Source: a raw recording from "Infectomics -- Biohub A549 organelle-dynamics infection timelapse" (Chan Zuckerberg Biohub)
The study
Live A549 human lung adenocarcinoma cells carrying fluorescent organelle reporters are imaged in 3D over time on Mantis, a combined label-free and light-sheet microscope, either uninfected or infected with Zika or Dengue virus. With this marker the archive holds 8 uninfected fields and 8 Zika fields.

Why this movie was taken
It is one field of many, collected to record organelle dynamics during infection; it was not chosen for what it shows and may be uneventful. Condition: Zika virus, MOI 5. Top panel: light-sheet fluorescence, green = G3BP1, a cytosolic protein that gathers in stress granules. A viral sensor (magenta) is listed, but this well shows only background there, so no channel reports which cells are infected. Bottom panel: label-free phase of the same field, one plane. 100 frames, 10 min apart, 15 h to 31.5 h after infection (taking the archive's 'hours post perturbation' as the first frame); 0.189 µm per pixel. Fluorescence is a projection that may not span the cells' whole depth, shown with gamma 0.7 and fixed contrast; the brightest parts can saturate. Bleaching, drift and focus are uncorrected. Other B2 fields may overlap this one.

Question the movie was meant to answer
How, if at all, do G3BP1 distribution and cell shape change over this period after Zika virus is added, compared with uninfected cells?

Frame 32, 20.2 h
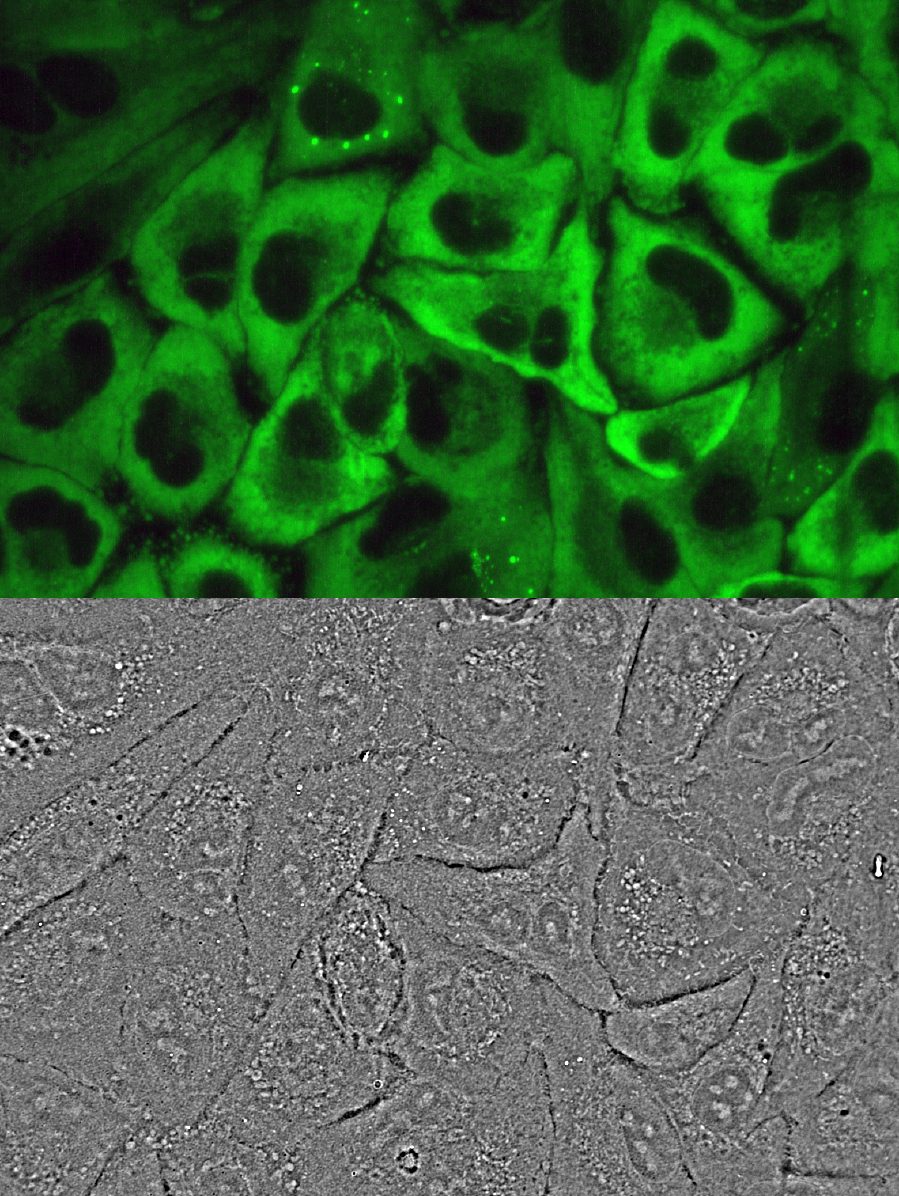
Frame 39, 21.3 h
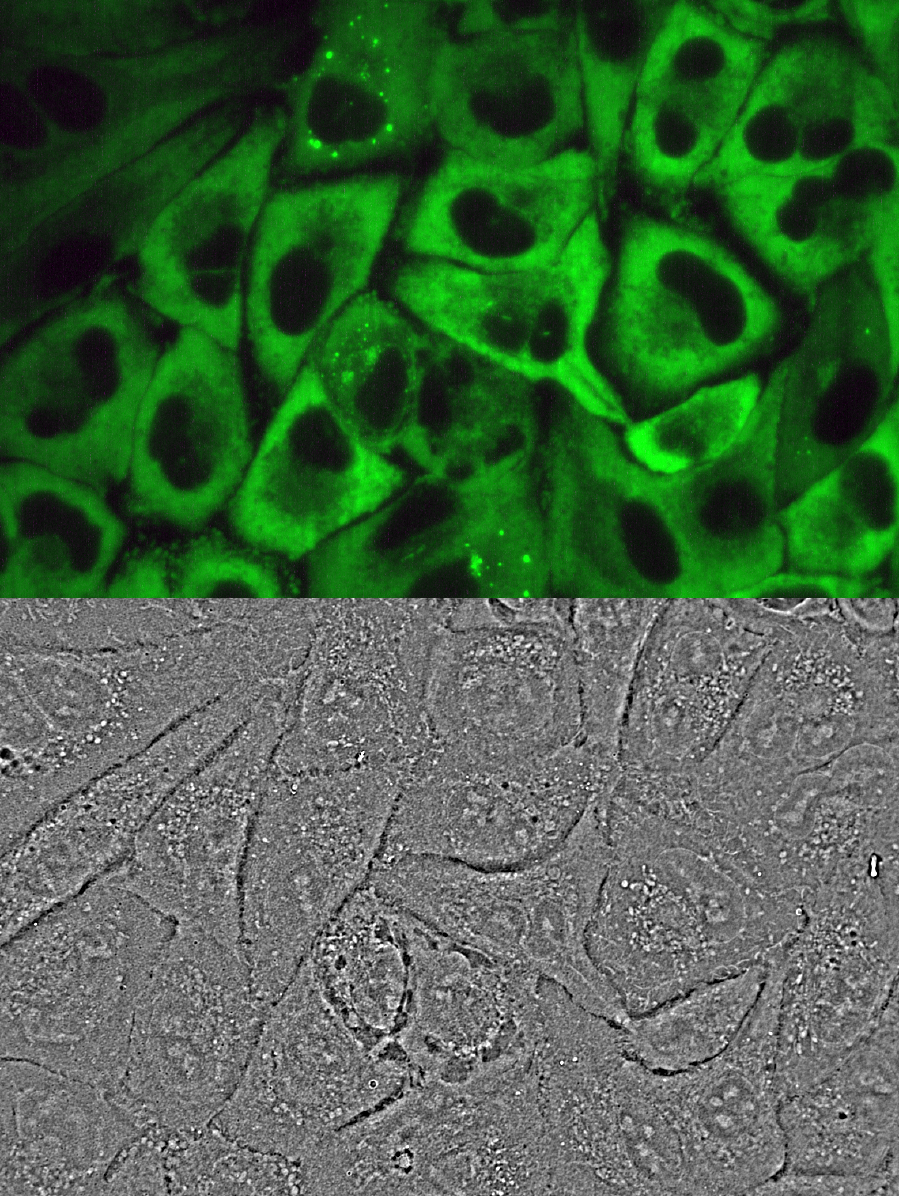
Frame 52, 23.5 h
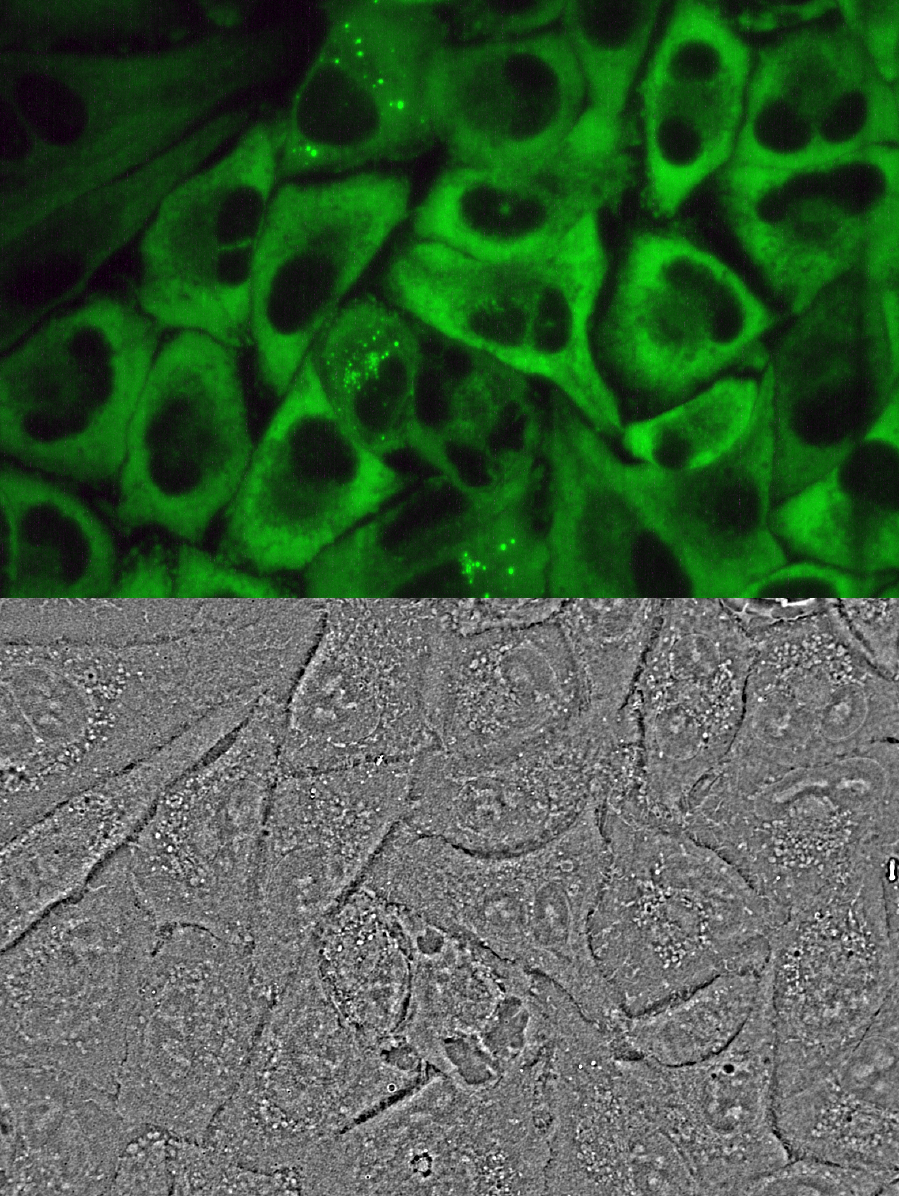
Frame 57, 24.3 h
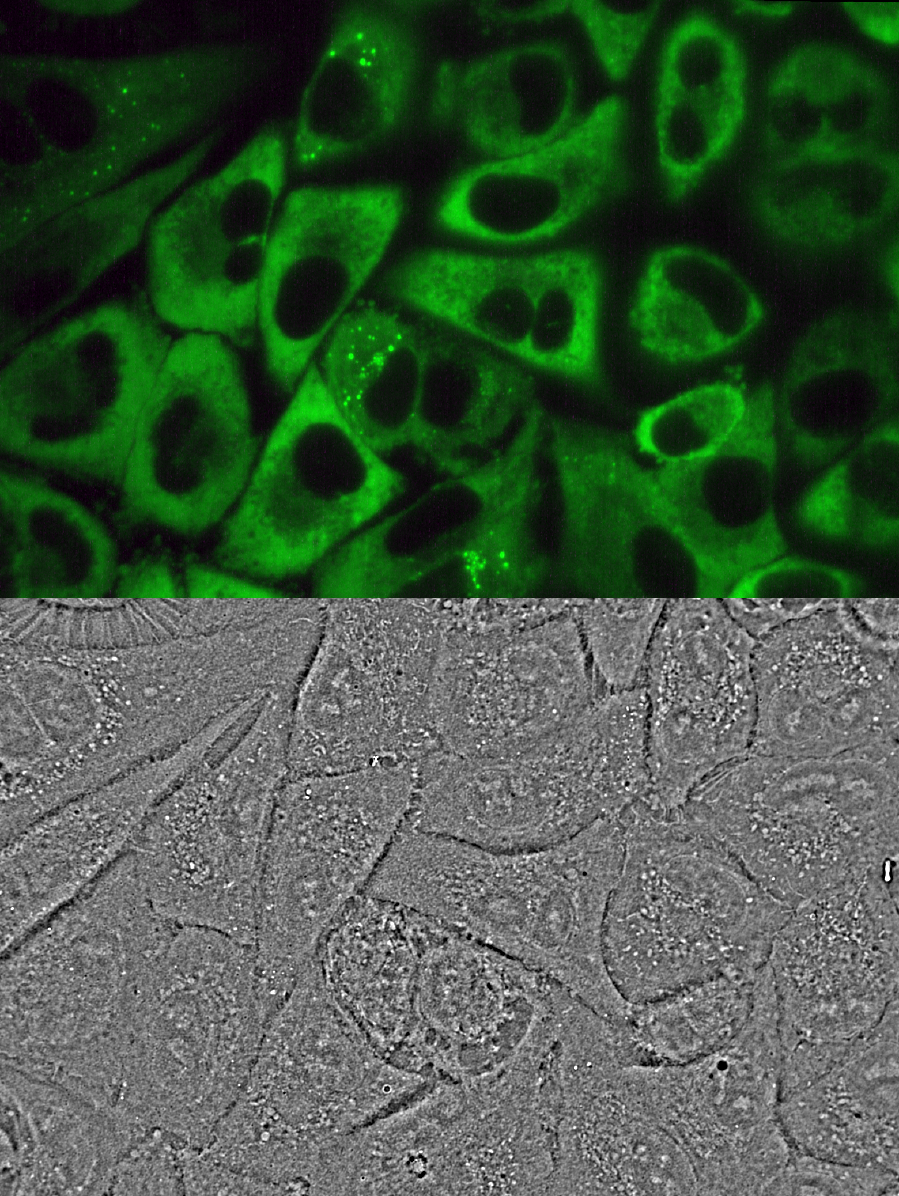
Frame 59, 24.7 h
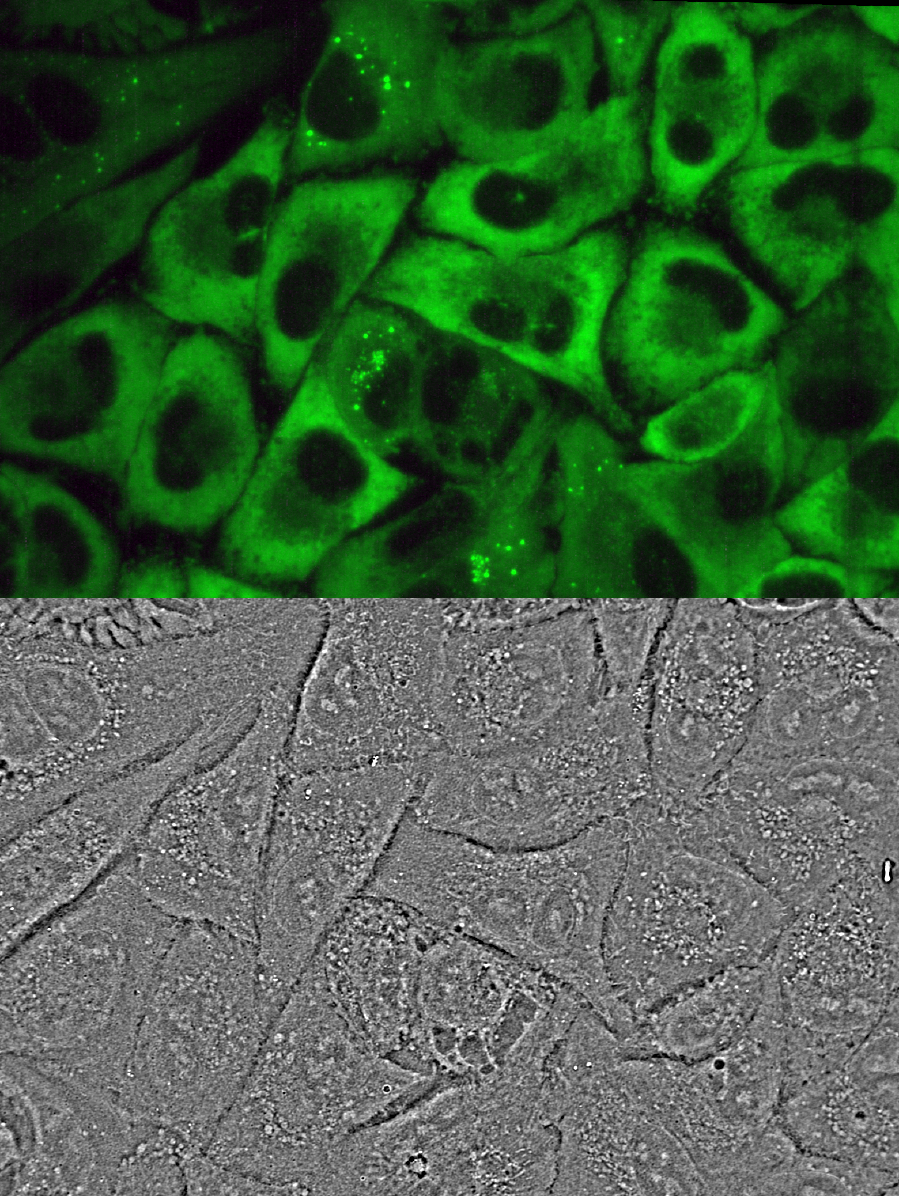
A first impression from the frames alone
The delay from G3BP1 puncta to death runs from about an hour to more than 12 h in neighbouring cells. The top cell gains puncta in one 10-min step at about 18.8 h and still has them at 31.5 h, spread, attached and with a clear nucleus. The long-nucleus cell gains puncta at about 30.3 h and has collapsed by 31.2 h. In other work Zika blunts stress-granule assembly, so granules lasting nearly 13 h are unexpected. They could mark a cell whose antiviral response contains infection, or puncta that are no longer dynamic, while the late cell's granules could be part of a terminal programme. These may be two kinds of condensate that look alike. That split is inference.

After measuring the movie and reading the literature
G3BP1 spots precede death by no fixed delay
Among 14 hand-picked cells with bright spots of the stress-granule protein G3BP1 in Zika-treated wells, 5 died on film between about 50 minutes and 8 hours after their latest spots appeared, while 9 had not died by the end, 4 of them after holding spots for 10 hours or more.

The tests that would decide the proposed split are missing: no infection readout per cell, no composition or photobleaching, no matched death rate for cells without puncta, and too few cells to test for two populations. What follows concerns timing.

The reported contrast is real, one cell against one. The top cell gains puncta in one 10-min step at 18.8 h and keeps them, attached and spread, to 31.5 h. The long-nucleus cell gains them at 30.3 h and has contracted by 31.2 h. The longer figure is a lower bound on granule life, because that cell never dies on film.

Fourteen puncta cells were followed by hand in four Zika fields. Five died, all in B2, at about 0.8, 3, 3, 3.5 and 8 h after their latest onset. Nine had not died by the end; four held puncta for 10 h or more, two in B2 and two in C2. Four of 14 fell to almost none and later gained a strong second wave. The clearest, upper left in this same field, lost about 40 puncta by 16.7 h, regained them from 23.8 h and died about 3 h later. One main-field cell died with no puncta in the frames viewed. So there is no fixed delay in this sample; whether puncta alter the risk of death was not tested.

Evidence against a simple single kind must be stated. The late cell's puncta have somewhat higher contrast than those of the top cell at onset. Two waves that cleared measured 0.90-0.93 µm across, three that preceded death 0.74-0.78 µm. These widths are near the resolution limit and rest on five waves, but they leave two kinds of condensate open. Intermediate delays and shared abrupt onset speak the other way.

No puncta-filled cell was seen in two uninfected fields of one well. Strict spot counts stay at 0-7 there while Zika fields reach 26-88, but looser thresholds overlap, and dying-cell debris contributes. C2 also carries the sensor and lacks a matched control. Projection could hide some puncta, and brief control pulses could be missed.

The likeliest account is the known asynchronous, sometimes reversible antiviral condensation of G3BP1. Stress granules, RNase L-dependent bodies and even infection of individual cells are inference. No paper accompanies the archive. The nearest paper opened reports that flaviviruses suppress granules and mentions sporadic oscillation with dengue; an earlier oscillation paper could not be opened. Small G3BP1 bodies in A549 are described after dsRNA. What is left as new is descriptive: per-cell durations and times to death in Zika-treated A549 cells.

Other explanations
(1) Two condensates, persistent and terminal: about 15%. Against: intermediate delays near 3 h in 3 cells, and shared one-step onset. Measurements are mixed: top-cell onset and late cell have similar width (0.80 and 0.78 µm), but the late cell has higher contrast (2.96, quartiles 2.69-3.25, against 2.47, 2.33-2.84). Waves that cleared without death look wider (upper-left first wave 0.93, B2_001001 transient 0.90 µm) than waves before death (upper-left second 0.77, long nucleus 0.78, B2_001001 0.74); upper-left quartiles do not overlap (0.83-1.07, 0.74-0.80). Only 2 against 3 waves, near the resolution limit and focus-dependent; this neither proves nor excludes two kinds. (2) RNase L-dependent bodies in some or all cells: about 35%, overlaps the main account; untested. (3) Reporter aggregates independent of virus: about 5%; none seen in 2 controls, and they clear in some cells, but controls are one well and short pulses could be missed between viewed frames. (4) Persistent puncta harden: about 20% for the long-lasting cells; contrast rises (2.47 to 3.78; 2.90 to 3.72), but falling background gives the same. (5) Persistent cells contain infection: about 15%, untestable here. (6) Puncta raise death risk with variable delay: not excluded, no matched negative cells counted. (7) Light dose alone: unlikely, controls share timing.

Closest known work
Nearest opened: PMC5225315 (by keyword): dengue and Zika suppress stress granules and eIF2alpha phosphorylation; it mentions few, sporadically oscillating granules in dengue-infected Huh7 cells. Same: flavivirus and on/off granules. Differs: Huh7, no per-cell delay to death in the passages read. It cites Ruggieri 2012 (PMC3873964), titled on oscillation of translation and stress granules marking the response to virus infection; could not be opened, title only, probably the closest precedent. PMC6613768 (opened by keyword): fixed Huh7, Zika MOI 5, 24 h, TIA-1 granules limited; same virus and MOI, no time course. PMC7008361 (opened by keyword): RNase L-dependent small round G3BP1 bodies in A549 and U-2 OS after dsRNA, live-imaged; same cell line, different stimulus. PMC11236161 (abstract only): Zika NS2B inhibits granule formation. PMC8976915 (abstract only): paracrine granules in uninfected bystander cells. Left as new, not found in limited searching: per-cell puncta duration and time to death in Zika-treated live A549 cells.

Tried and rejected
Loose whole-field spot counts did not separate Zika from control; one control (B1_000000) rose like the Zika fields. At relative contrast over 0.35 and 0.5 that control still overlaps Zika fields; only the strictest threshold (0.7) separates the later parts. Template matching for field overlap was inconclusive. Size and contrast comparison was mixed and does not settle a dichotomy; spots are re-counted across frames, so not independent. A survival curve was not attempted: 14 hand-picked cells, 9 censored. Projection, display and excerpting: gamma was inverted for measurements; saturation 0.03-0.11% in two main frames. The projection may miss depth, so absence could be puncta outside it, mainly a concern for low-count cells; it would not easily explain tens of puncta clearing and returning across the flat upper-left cell. Raw volumes were not available. Defocused frame 57 lowers counts (top cell 8, one C2 cell 1) but makes no onset. Hand-placed moving regions can include neighbours. Controls were viewed at about 80-90 min spacing, so a 40-min pulse could be missed by eye; 10-frame medians can also hide it.

